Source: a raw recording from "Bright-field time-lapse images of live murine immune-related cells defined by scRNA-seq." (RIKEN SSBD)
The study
The depositors filmed single live mouse cells in bright field, then isolated each with an automated cell picker and assigned its type by single-cell RNA sequencing. One set covers three cell lines (T cell, leukemia, hematopoietic progenitor); the other covers primary blood CD4+ T, CD8+ T and B cells.

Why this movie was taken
It is one of many recordings in a collection pairing live-cell images with sequencing-defined types, and was not chosen for any event. This cell was typed as the leukemia line; the three lines were apparently imaged as a mixture (inferred from the file name). No treatment, stimulus or control is recorded; medium, temperature and substrate are unknown. Single panel, greyscale transmitted light, one focal plane, Nikon Ti2-E, 20x objective. There is no fluorescent marker: brightness is optical contrast and depends on focus. 30 frames, 1 min apart, 0 to 29 min. The field is 32 x 32 µm (0.08 µm per pixel as shown, enlarged 4x from 0.32 µm pixels, so fine detail is limited). The crop appears re-centred on the cell in each frame, so travel across the dish cannot be read. No structures are labelled.

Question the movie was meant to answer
No specific question is stated for this movie; what can be described is whether, and how, the cell's outline, size and internal texture change over 29 min.

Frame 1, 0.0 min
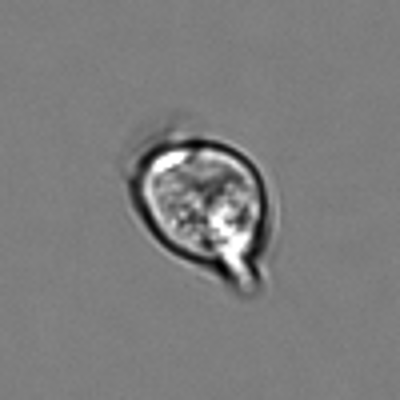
This is a single mouse leukemia-line cell, later typed by its RNA, filmed without any label, so contrast comes from refraction at the membrane, nucleus and organelles. In blood-lineage cells generally, a thin actomyosin cortex under the membrane sets the shape. Even tension keeps a suspended cell round, while locally weaker or stronger contraction, or directed actin growth, lets it bleb, polarise or extend a rear uropod. The nucleus usually fills much of such a cell, with mitochondria and vesicles crowded into the remaining cytoplasm. With no stimulus recorded, the movie can probe only how far this cell remodels its shape and contents, and whether it moves, on its own over 29 minutes.

At the start the cell is already polarised: a smooth body about 10 µm across tapers into one stubby projection roughly 2–3 µm long. The sharp, continuous boundary and mottled interior suggest an intact cell. Strongly refracting material runs from the cytoplasm into the neck, so the projection appears continuous with the cell body. It resembles a uropod, but a bleb, a retraction tail or an attached fragment could look similar, and one frame cannot show its direction of change. Faint contrast just outside the opposite side may be a thin, out-of-focus ruffle or lamella, which would fit a front–rear axis. The nuclear border cannot be resolved confidently.

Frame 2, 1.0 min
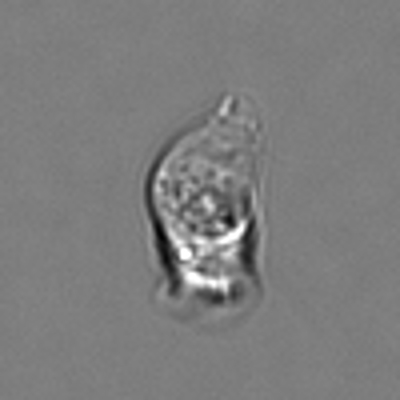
Within one minute the cell has given up its rounded body and stretched to roughly 18–19 µm long by 8–9 µm wide, showing that its cortex is highly dynamic. The narrow stub is gone. On roughly that side the body now forms a broad neck ending in a faint, flared skirt, while the opposite end thins into a low-contrast, pointed tip. Low contrast at both ends suggests thin or flattened cytoplasm, although tilt or focus could contribute. Actin-driven protrusion at one end with myosin contraction around the neck would fit, and blood-lineage cells can remodel this fast; a roll exposing a different profile could explain part of the change.

The granular interior sits in a rounded mass bounded by a sharp arc above the neck, possibly the nucleus or crowded organelles held behind a constriction. A stable uropod is now less likely than a transient projection. Although the crop follows the cell, the background texture slides behind it and so records travel: the cell's centre has moved 2–3 µm toward the skirt, within the minute-to-minute jitter of a stationary cell, so front and rear remain unassigned.

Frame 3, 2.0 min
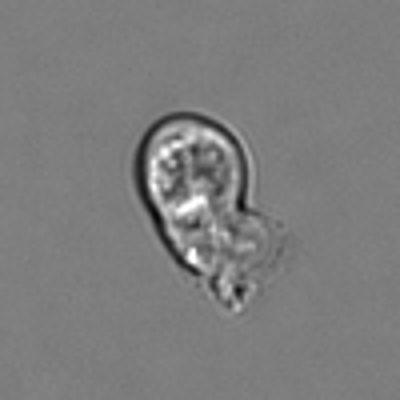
The cell has pulled in its thin, pointed end and moved about 5 µm the other way, toward the narrow end where its irregular outline is now concentrated, judged by the shift of the background texture. The former tip, now a smooth, strongly refracting dome, is therefore the rear, and total length has fallen from about 19 to 16–17 µm. Cortical tension probably rounded this end as its thin cytoplasm retracted, although a roll or refocusing could sharpen the rim too.

The symmetric skirt has given way to a faint lobe bulging 3–4 µm from one flank and a small, granular knob at the tip, both on the leading side. The lobe's low contrast fits a thin actin-driven sheet, but a bleb is possible; the knob could be a ruffle or a folded remnant of the skirt, and a retracting tail is unlikely at this end. The strong arc inside is now a short bar across the body, so the internal mass has shifted or turned; whether the bar marks a nuclear edge or a constriction is unclear.

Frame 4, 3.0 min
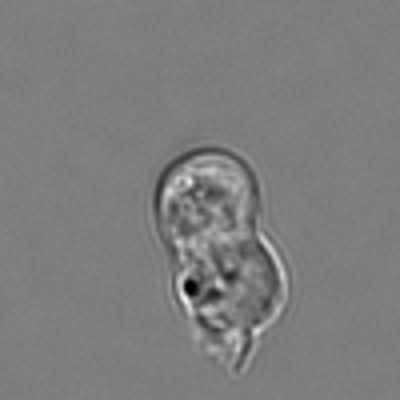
The cell has turned the flank lobe into a second, well-filled body segment while moving almost 10 µm in the minute with this segment ahead of the dome. It now looks two-lobed, with a dome about 8 µm wide joined across a waist of roughly 7 µm to a segment about 9 µm wide. The lobe's smooth, convex rim and mottled contents suggest cytoplasm has moved into it, as expected when a leukocyte pours its contents into a leading pseudopod. This makes the thin actin sheet proposed earlier less likely than a pressure-driven bulge or thick pseudopod. Its rim contrast is opposite to the dome's, however, so it probably lies at another height, and a tilt could exaggerate its growth.

The bar across the body has disappeared, arguing against a fixed nuclear edge. A dark granule near the opposite flank is probably the refractile one seen bright there before, inverted by focus. The terminal knob has given way to a faint flap and a 3–4 µm spike; at the leading end these are more likely ruffles or folded membrane than a retraction fibre. The waist could reflect local actomyosin contraction; nothing here establishes cell division.

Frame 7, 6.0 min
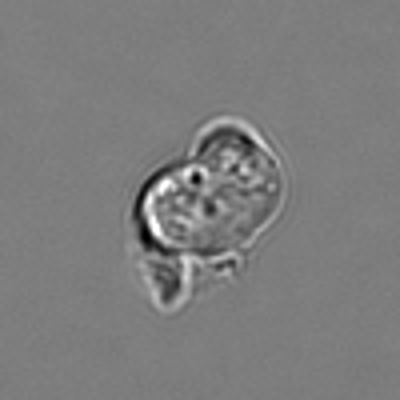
The cell keeps travelling with the same protrusive end in front, about 15 µm in three minutes, but slows from about 8 to 3 µm per minute as it draws its elongated body into a compact mass. The body, projections excluded, holds near 15 µm long until 4 min, then shortens to about 11 µm and broadens to about 12 µm as the dome narrows and a new bulge swells from one flank. The dark granule ends about half as far from the dome's apex, so the dome, now clearly the rear, has probably emptied forward into the body. Cortical contraction at the rear and yielding at the flank would explain this; the granule's steady place near one flank argues against a large roll, though tilt remains possible.

At the front, several 3–4 µm fingers appear by 4 min, give way to a folded fringe, then to a thick lobe and small fold. This fast turnover suggests actin-rich ruffles and short-lived pseudopods. A uropod with retraction fibres is unlikely because this end leads. I earlier favoured only a transient projection; the site itself now looks persistent.

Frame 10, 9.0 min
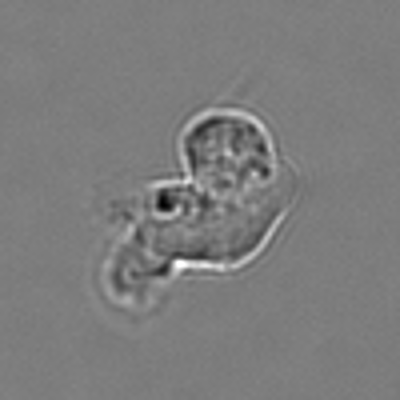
The cell reverses its compaction and speeds up again, travelling about 21 µm in three minutes toward its old protrusive site. By 7 min the flank bulge has merged into an oval about 17 µm long; at 8 min the cell is a shorter teardrop with only a faint flap near its broad end, and by 9 min it spans about 18 µm. The old protrusive site now carries a lobe 5–6 µm across, while the opposite dome has refilled into a granular head 7–8 µm wide, set off by a sharp notch on one flank. Local myosin contraction there, with actin growth or a pressure-driven bulge at the leading end, would explain this.

A faint, fine strand extends from the head end from 7 min onward and reaches about 4 µm. It points back along the path just travelled, so it is probably a retraction fibre, of the kind left at the trailing edge of moving cells (PMC11081009). The head is thus the rear and the lobe the front. Granules gathered in the head would fit a uropod, where leukocyte lysosomes collect during movement (PMC8184920). The smoother mid-body might be the nucleus, but no border is resolved. The large granule stays near the same flank, again arguing against a large roll.

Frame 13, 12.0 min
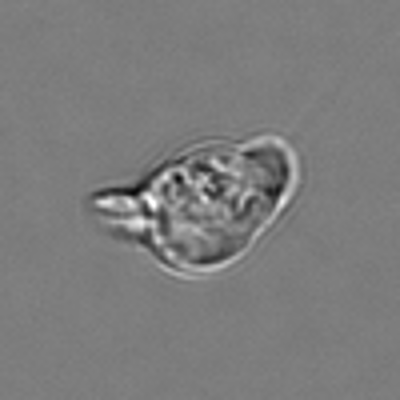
The cell moves another 17 µm or so with its persistent protrusive site in front, veering gradually as it goes: a run of almost 10 µm in the first minute falls to 3–5 µm per minute. Along the way it retracts its old lobe, bulges from one flank, then gathers its contents into a compact oval. By 10 min the lobe has shrunk to a faint fringe, and the granular contents have drawn back from the head's tip, leaving a smoother cap. By 11 min the flank beside the large granule has swollen into a dome, separated from the head by a deep cleft. A minute later the cleft is almost erased, which fits local, reversible cortical contraction and pressure-driven flow and argues against division.

At 12 min the protrusive site carries a strongly refracting, two-pronged projection 4–5 µm long, perhaps a ruffle folded out of the focal plane; because this end leads, a forked tail is unlikely. The faint strand persists at the head end, keeping its direction and looking at least as long while the head shrinks. That strengthens the case for a retraction fibre trailing from a rear-facing head.

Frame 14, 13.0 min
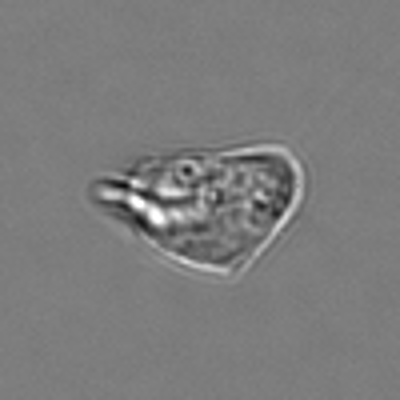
The cell almost stops, moving only about 1 µm this minute, and reshapes its compact oval into a wedge, with a broad head tapering continuously into the persistent protrusive site. The two prongs give way to a single pointed tip, and strongly refracting ridges now run from it about 5 µm into the body. This suggests that they are surface folds or a thickened, bundled cortex drawn out along the long axis, probably by contraction there, rather than two separate fingers. Total length stays near 17 µm, so material has mainly been redistributed.

The last notch beside the head is gone, and granular contents again reach close to its tip, as expected if cytoplasm flowed back once a local constriction relaxed. The opposite flank meets the straightened head edge at a sharp corner. Pressure alone would round such a corner, so a membrane fold, local anchorage or overlapping edges is more likely. The large granule keeps its flank, again arguing against a large roll.

The head strand is faint but keeps its place and direction, so the head remains the rear. The folded, tapering tip is best read as a former front drawn thin during a pause, although a tail-like shape alone could suggest the reverse.

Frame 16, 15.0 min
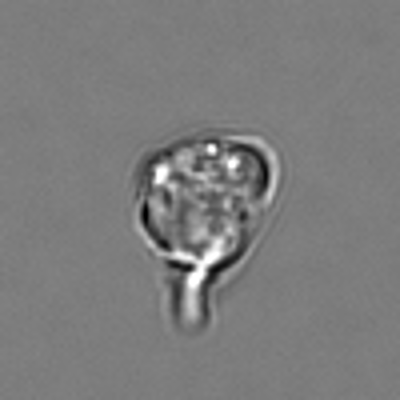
The cell stays almost in place while it first stretches, then gathers most of its volume into a rounded body with one narrow handle, as expected if contraction drives cytoplasm out of the tapered end. At 14 min it is about 19 µm long, with a thin spike and frayed folds at that end. The sharp corner has smoothed away, so it was probably a transient fold or anchorage. By 15 min the body is about 11 µm across and the handle about 5 µm long. Refractile ridges converge on the neck, suggesting a cinched, folded cortex there, while a smooth cap bulges from the far side.

Lymphoid leukaemia cells are known to form similar "hand-mirror" shapes with a uropod as the handle, but here the cap is the old rear: it holds its place on the dish to within about 2 µm, and its strand is clear at 14 min, then barely detectable. The handle's axis lies roughly 90° from the old spike, whose end has withdrawn about 5 µm. With the rear fixed, a new projection from the flank, or the old front swung round, explains this better than a roll of the whole cell. The large granule can no longer be followed confidently. A hand-mirror outline alone therefore does not reverse the polarity.

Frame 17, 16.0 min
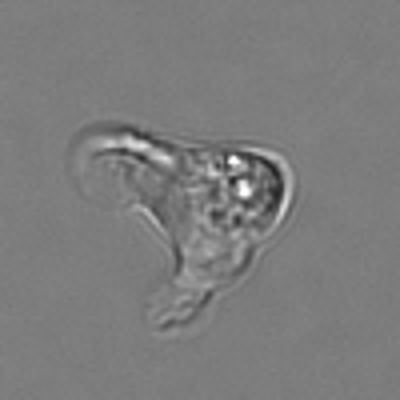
The cell has broken its hand-mirror shape within a minute by pushing out a second extension, about 8 µm long, from the flank beside the handle, while its rear cap stays in place on the dish. Its faint, rounded fringe fits a thin actin-rich lamella, and the refractile band along one edge is probably a fold or thickened cortex. Growth this fast is within reach of leukocyte protrusion, perhaps helped by unfolding stored membrane.

The old handle persists as a paler, frayed projection about 5 µm long, still at nearly the same spot on the dish. Its neck has widened and lost its converging ridges, so the cinch there has probably relaxed, although a focus change could also soften it. A smooth, concave margin now spans the two extensions, as expected if cortical tension pulls an edge between anchored points; adhesion remains a guess. Granules now fill the formerly smooth cap, leaving granule-poor cytoplasm along that margin.

The single-uropod reading is therefore weaker: with the rear fixed, these look like two extensions competing to become the next front, and neither has yet moved the cell.

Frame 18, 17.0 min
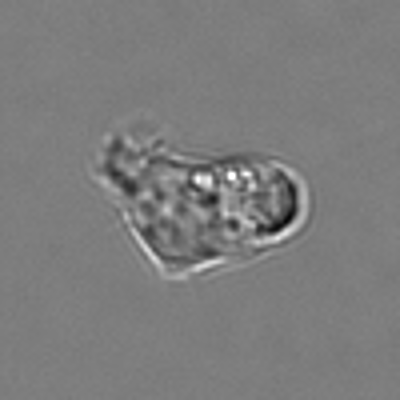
The cell settles the competition between its two extensions and sets off again: the old handle is gone, and the cell has moved about 8 µm toward the newer flank extension, now the leading end of a single long axis about 17 µm long. Contraction probably pulled the handle's cytoplasm back into the body. A sharp corner now sits near its former base on the cell, although a tilt could hide a remnant.

Mottled, granular cytoplasm now fills the formerly granule-poor region beside the concave margin, and that margin has straightened. Inward flow pushing against a locally taut cortex would explain both; the corner has travelled along with the body, so adhesion to the dish there is unlikely. The opposite, rear end narrows to a smooth dome about 6–7 µm wide, as expected if it supplied some of this cytoplasm.

The winning extension has lost its smooth, rounded fringe and refractile band, ending instead in frayed folds about 4 µm across. Because this end leads, these are more likely actin-rich ruffles at a new front than a lamella collapsing as it retracts. After a pause of about four minutes the cell has one axis and one direction again.

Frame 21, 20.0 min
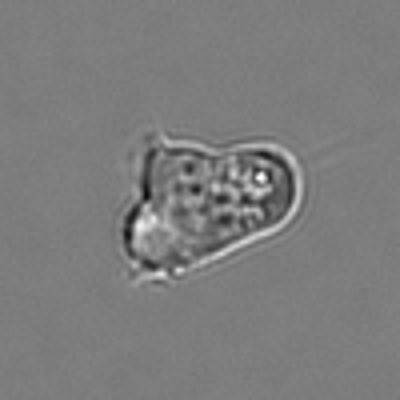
The cell crawls on away from its rounded, granule-rich dome, about 11 µm in three minutes, while the rest of its margin tries out a new protrusion almost every minute. By 18 min a pale, granule-poor extension about 5 µm long pushes from the flank while the frayed tuft shrinks. By 19 min that extension is gone, and a broad, granular lobe with a faint, thin rim has swollen out, separated from the dome by a deep notch. By 20 min this lobe has shrunk to a spiked corner, the notch is shallow, and a smooth, pale bulge 4–5 µm across rises beside it. The single axis at 17 min was only brief, but the direction of travel outlasts these shapes.

The clear contents fit a bleb or fresh actin-rich cytoplasm that excludes organelles, with contraction probably moving volume between sites. Refractile granules remain mostly in the dome, and faint strands trail at least 5 µm beyond it, pointing back along the way the cell came. Retraction fibres from an organelle-rich rear fit both; other moving leukocytes also gather lysosomes in the uropod (PMC8184920).

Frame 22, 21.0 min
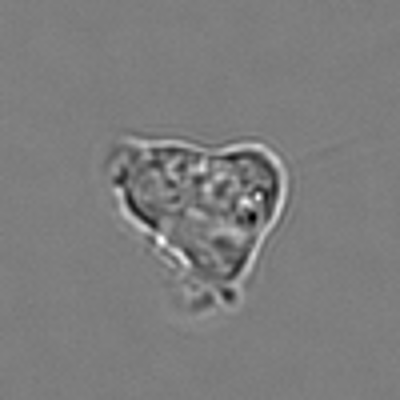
The cell pulls in its pale bulge and spreads into a three-cornered, heart-like shape while moving about 7 µm away from its rounded dome, which remains one corner; two separate protrusive sites form the others. The former spiked corner widens into a blunt, folded edge about 2 µm farther from the dome and leads this advance. The other corner carries a frayed tuft about 5 µm wide with a faint fringe, as expected of thin actin-rich ruffles. On the dish it lies close to where the bulge stood a minute earlier, so the body may have slid past a site that stayed put. The bulge's quick loss fits a bleb resealed by new cortex, its cytoplasm probably pushed toward these corners, though a tilt could hide part of it.

The margin between the two active corners is now nearly straight and strongly refracting, which suggests taut or folded cortex held between them; adhesion remains a guess. Most granules stay toward the dome and spiked corner, leaving smoother cytoplasm behind the new tuft.

The strand beyond the dome keeps its direction, opposite to the travel, so the dome is the rear, with two competing fronts rather than one.

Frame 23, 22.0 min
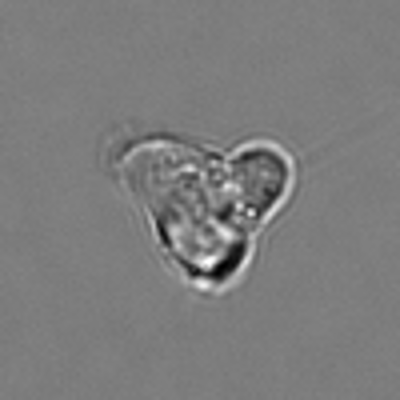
The cell now shifts sideways toward one of its two competing corners: the whole cell, dome included, moves about 6 µm toward the corner that carried the frayed tuft. The tuft itself is gone, replaced by a smooth, blunt cap with a thick, strongly refracting edge, as expected if ruffles gave way to a rounded, cytoplasm-filled pseudopod or contraction thickened the cytoplasm there. The other corner has smoothed from a folded edge into a pale, broad lobe with a faint fringe about 1–2 µm beyond it, which fits spreading, thinner cytoplasm. The opposite contrast of these two corners could also mean the cell tilted, lifting one relative to the other.

The dome has become more bulbous, bounded by a sharp notch on one side and a shallow one on the other. Its bright granules now sit near this neck, leaving smoother contents at the tip. Cortical constriction at the neck, with fluid filling the tip, would explain both. The taut margin's bright segment has vanished, favouring a transient fold over lasting anchorage.

A faint strand now reaches about 7–8 µm past the dome. It has swung by about 10° as the cell side-stepped, in the sense expected of a fibre held somewhere behind.

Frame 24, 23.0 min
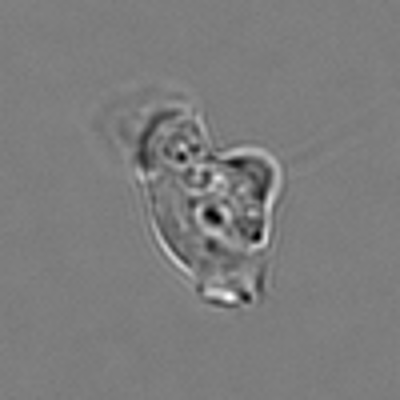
The cell pauses, its centre moving less than 1 µm, and extends both competing corners at once, lengthening between them from about 14 to 16–17 µm, while the dome shrinks and flattens and has probably supplied some of the cytoplasm. The broad lobe narrows into a granule-filled head about 5 µm wide, with a faint veil reaching 3–4 µm beyond it. That fits a thin actin-rich lamella followed by inflowing organelles.

The other corner has lost its thick cap and become a pale, granule-poor skirt ending in a refractile edge about 4 µm wide, probably folded membrane. It looks thin, so the rounding I described at 22 min was brief. The dome's rim stops at a sharp corner above this skirt, suggesting that the two lie at different heights.

A dark spot about 2 µm across, ringed brightly, appears mid-cell. It could be a vacuole or macropinosome, or a refractile body brought to another focus. The strand beyond the dome keeps its direction, so the dome remains the rear, and opposed pulls from two fronts, with neither yet winning, would explain why the cell stretches without moving.

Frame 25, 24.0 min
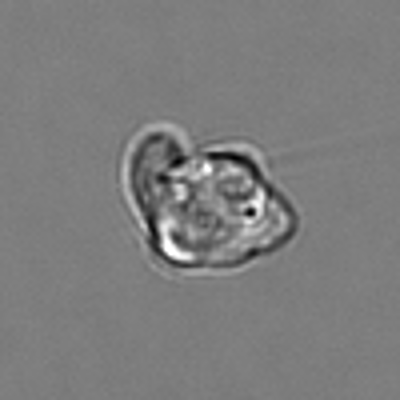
The cell ends its two-ended stretch by moving: it lets go at the skirt, contracts, and shifts 6–7 µm toward the curled lobe, so that corner has won for now. The axis between the competing corners shortens from 16–17 µm to about 12 µm. The pale skirt is gone, leaving a smooth margin with a bright inner crescent, as expected if the cortex rounded and thickened there as a losing front was pulled in. The rim's contrast changes around much of the cell, so refocusing or tilt may exaggerate this.

The winning corner is a smooth, curled lobe about 4–5 µm wide, now nearly free of granules and set off by a deep notch. The organelle inflow I inferred at 23 min was therefore brief; a bleb or folded-back pseudopod fits better. Beside the flattened dome, a blunt wedge about 3 µm long bulges out, probably fed by displaced cytoplasm.

The large ringed spot has vanished from mid-cell, and a smaller one lies near the wedge; whether they are the same body is unclear. Beyond the dome, faint strands reach about 10 µm and have swung back by about 20°, reversing their earlier turn as the cell reverses its side-step. A fibre held behind would swing this way, which supports a trailing dome.

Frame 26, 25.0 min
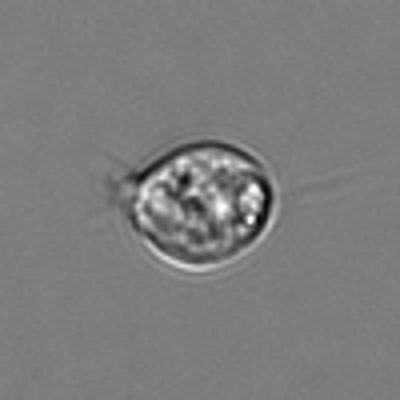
The cell ends the contest between its corners by rounding up almost completely while still drifting about 4 µm toward the side that won: within a minute the curled lobe, its deep notch and the blunt wedge are gone, leaving a smooth oval about 11 by 10 µm. Cortical tension has probably become more even around the margin, returning cytoplasm from the projections to the body. The lobe's rapid, complete loss fits a bleb or unanchored pseudopod, and the notch's disappearance again argues against division.

One site escapes the rounding, a frayed tuft about 2 µm long with faint, fine extensions. It could be new actin-rich ruffling or the lobe's collapsed remnant. A cluster of bright granules lies at the opposite pole under a strongly refracting rim, and the faint strands beyond it reach about 10 µm, leaving the field. Since the cell has moved away from this pole, it is probably an organelle-rich rear trailing retraction fibres, and the tuft marks what is left of a single front. The dark, ringed spot can no longer be identified among the coarse granules, perhaps because focus changed.

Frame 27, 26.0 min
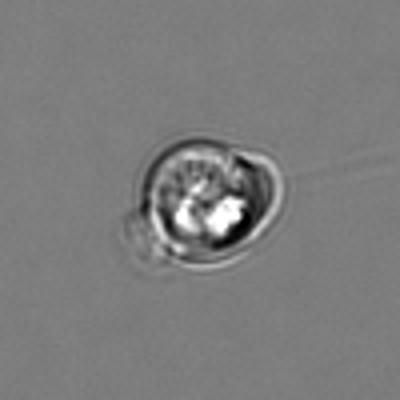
The cell stops travelling, with under 1 µm of movement, and stays nearly round, about 11 by 10 µm, which fits a lost front: without a sustained protrusion nothing pulls it on. Its cortical tension nevertheless seems to have become uneven again at the strand-bearing pole. A smooth, granule-poor cap 2–3 µm deep now bulges there behind a sharp notch, while a dark arc separates it from the granules. This fits a bleb, in which membrane lifts off the cortex and fluid enters while the old cortex holds organelles back; a fold or overlap at another height is also possible.

The bright granules now form two large clusters nearer the cell's middle, so the organelle-rich rear I described at 25 min was not stable. Their intense brightness probably depends partly on focus.

The opposite tuft has been replaced by a faint, broader fringe about 4 µm farther along the margin, as expected of thin ruffles shifting site. A partial roll could displace both granules and fringe. The strands keep their general direction, so the rear pole persists through the pause; a bleb beside them need not mean a new front.

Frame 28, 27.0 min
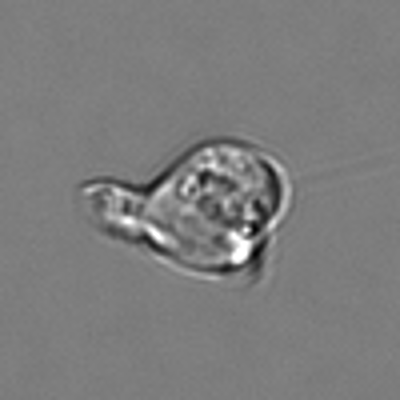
The cell breaks its near-round shape within a minute by pushing out a thick projection about 5 µm long and 4 µm wide, restoring a single axis about 17 µm long, but its centre has not yet moved. It emerges close to the fringe seen at 26 min and roughly opposite the strands. Actin-driven growth there, fed by cytoplasm squeezed from the body, would fit; its mottled contents and strongly refracting lower edge favour a filled pseudopod with folded cortex over a clear bleb. The shape resembles the hand-mirror of 15 min, but the strands mark the opposite pole, from which the cell has been travelling, so this handle is more likely a new front than a uropod.

The cap at the strand-bearing pole is now a shallow crescent, with granules close behind it, as expected if a bleb's cortex re-formed and retracted. The two bright clusters have given way to one smaller cluster near the margin, with a faint flap outside it; refocusing or a partial roll could contribute. Smoother contents now lie between the projection and the granules, perhaps inflowing cytoplasm or part of the nucleus.

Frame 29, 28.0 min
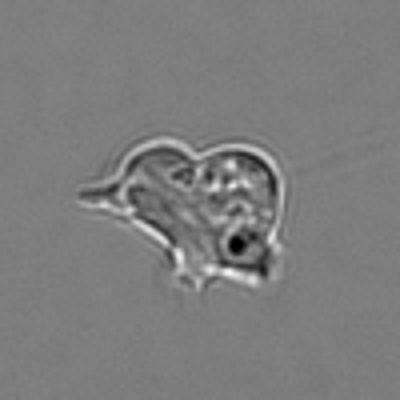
The cell starts moving again, 4–5 µm away from its strands, as it withdraws most of its thick projection within a minute and redirects cytoplasm into a smooth flank dome about 6 µm wide, so the single axis of 27 min was again brief. Only a spike about 3 µm long remains at the old site, probably a collapsed, folded remnant. No single projection is stable, but the leading half of the cell is.

The new dome is granule-poor and meets the granular half at a notch, as expected of a pressure-driven bulge beside locally contracted cortex. On the opposite flank, the formerly convex margin is now drawn straight toward a small forked tip, suggesting taut cortex between pinned or folded points.

A dark, ringed body about 1.4 µm across lies where the bright cluster was. Rim contrast has inverted too, so this is probably one refractile body at another focus, weakening my earlier vacuole reading. The strands still point away from the direction of travel, as expected if the granular half is the rear.

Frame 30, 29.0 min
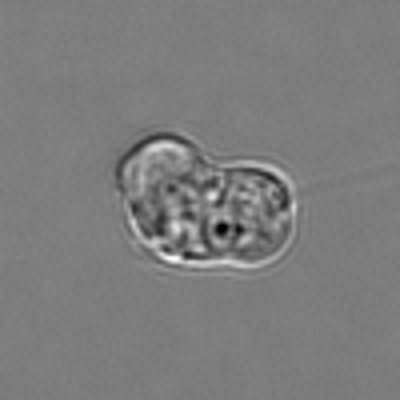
The cell ends the recording on the move, travelling 6–7 µm toward its flank dome while gathering in its sharp projections, leaving a smooth, two-lobed body about 14 by 11 µm. The spike and forked tip are gone, and the straight margin between them is now convex, so that flank was probably only transiently taut or pinned.

The flank dome remains, about 7 µm wide with a smooth, granule-poor cap, while granules now fill the formerly clear cytoplasm behind it. This fits a pressure-driven bulge at the front followed by inflowing organelles, though its inverted rim contrast suggests it lies at another height, and a partial roll could contribute. A shallow dent opposite the notch makes a waist of about 8 µm; earlier clefts vanished within minutes, so local contraction is likelier than division.

The dark, ringed body keeps its smaller companion and now lies nearer mid-cell, supporting one persistent refractile body. The strand also persists behind the cell. Over 29 minutes the cell has remodelled repeatedly without settling into a stable shape, yet it has travelled about 90 µm in a broad curve with the same kind of rear dome behind it, so its polarity is steadier than its outline.

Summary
This leukemia-line cell crawls: the background texture, which slides behind the re-centred crop, shows it travelling about 90 µm net in a broad curve over 29 min. Runs reach almost 10 µm per minute, with pauses near 12–16 and 25–27 min. It behaves as a pressurised, granule-filled body inside a mobile actomyosin cortex, a mechanism inferred from blood-lineage cells generally. It began rounded with one stub (0 min), stretched to 18–19 µm within a minute, and by 2 min was moving with an irregular, ruffling end in front and a smooth dome behind. Fingers, lobes and folds replaced one another at the front until a pause gave a hand-mirror shape at 15 min. A second extension appeared at 16 min, and the cell set off toward it at 17 min. Two corners competed from 21 to 24 min; the cell stepped toward one, stalled, then moved toward the other. It rounded to about 11 by 10 µm and stopped at 25–26 min. A thick projection came and went at 27–28 min as travel resumed. Deep notches formed and relaxed without division. Faint strands trail from the dome, marking the rear.

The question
The movie answers partly. Outline change is clear: the cell alternates between rounded, elongated and multi-lobed shapes, often within a minute (0–1, 15–17 and 24–28 min), and these changes accompany real migration. A round T-line cell from the collection, tracked the same way, shows no net movement, while another leukemia-line cell moves more than 100 µm. Size is only partly answered: length ranges from about 11 to 19 µm, but one focal plane gives no height, so volume change, flattening and tilt cannot be separated. Texture also changes: granules leave and refill lobes (10–13, 28–29 min), though brightness inversions with focus make individual organelles and the nucleus uncertain. The cause of remodelling is not answered, because there is no actin or myosin marker, perturbation or stimulus control, and one cell cannot represent its line.

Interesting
1. Faint strands trail from the rear dome from 7 min to the end, barely detectable at 15–16 min. They point back from the direction of travel and swing when the cell side-steps (21–24 min), as retraction fibres held behind would. Their presence and rear position are fairly certain; their identity and any attachment point are not. A membrane and integrin label, on adhesive and non-adhesive surfaces, would test this.

2. Granule-poor bulges appear quickly, and some then disappear or fill with granules (20–21, 28–29 min). This could be blebbing followed by cortex repair and organelle inflow. I am moderately confident, because thin lamellae or tilt could look similar. Faster 3D imaging of membrane and F-actin, with myosin or Arp2/3 inhibition, would separate these.

3. Extensions coexist while the cell stalls, and it then moves toward one (16–17, 22–24 min). They may compete for actin, membrane or tension to become the front, while the rear stays fixed. The sequence of shape and travel is clear but the mechanism is speculative. Rac and RhoA activity reporters, plus a chemoattractant gradient, would show how one front wins.

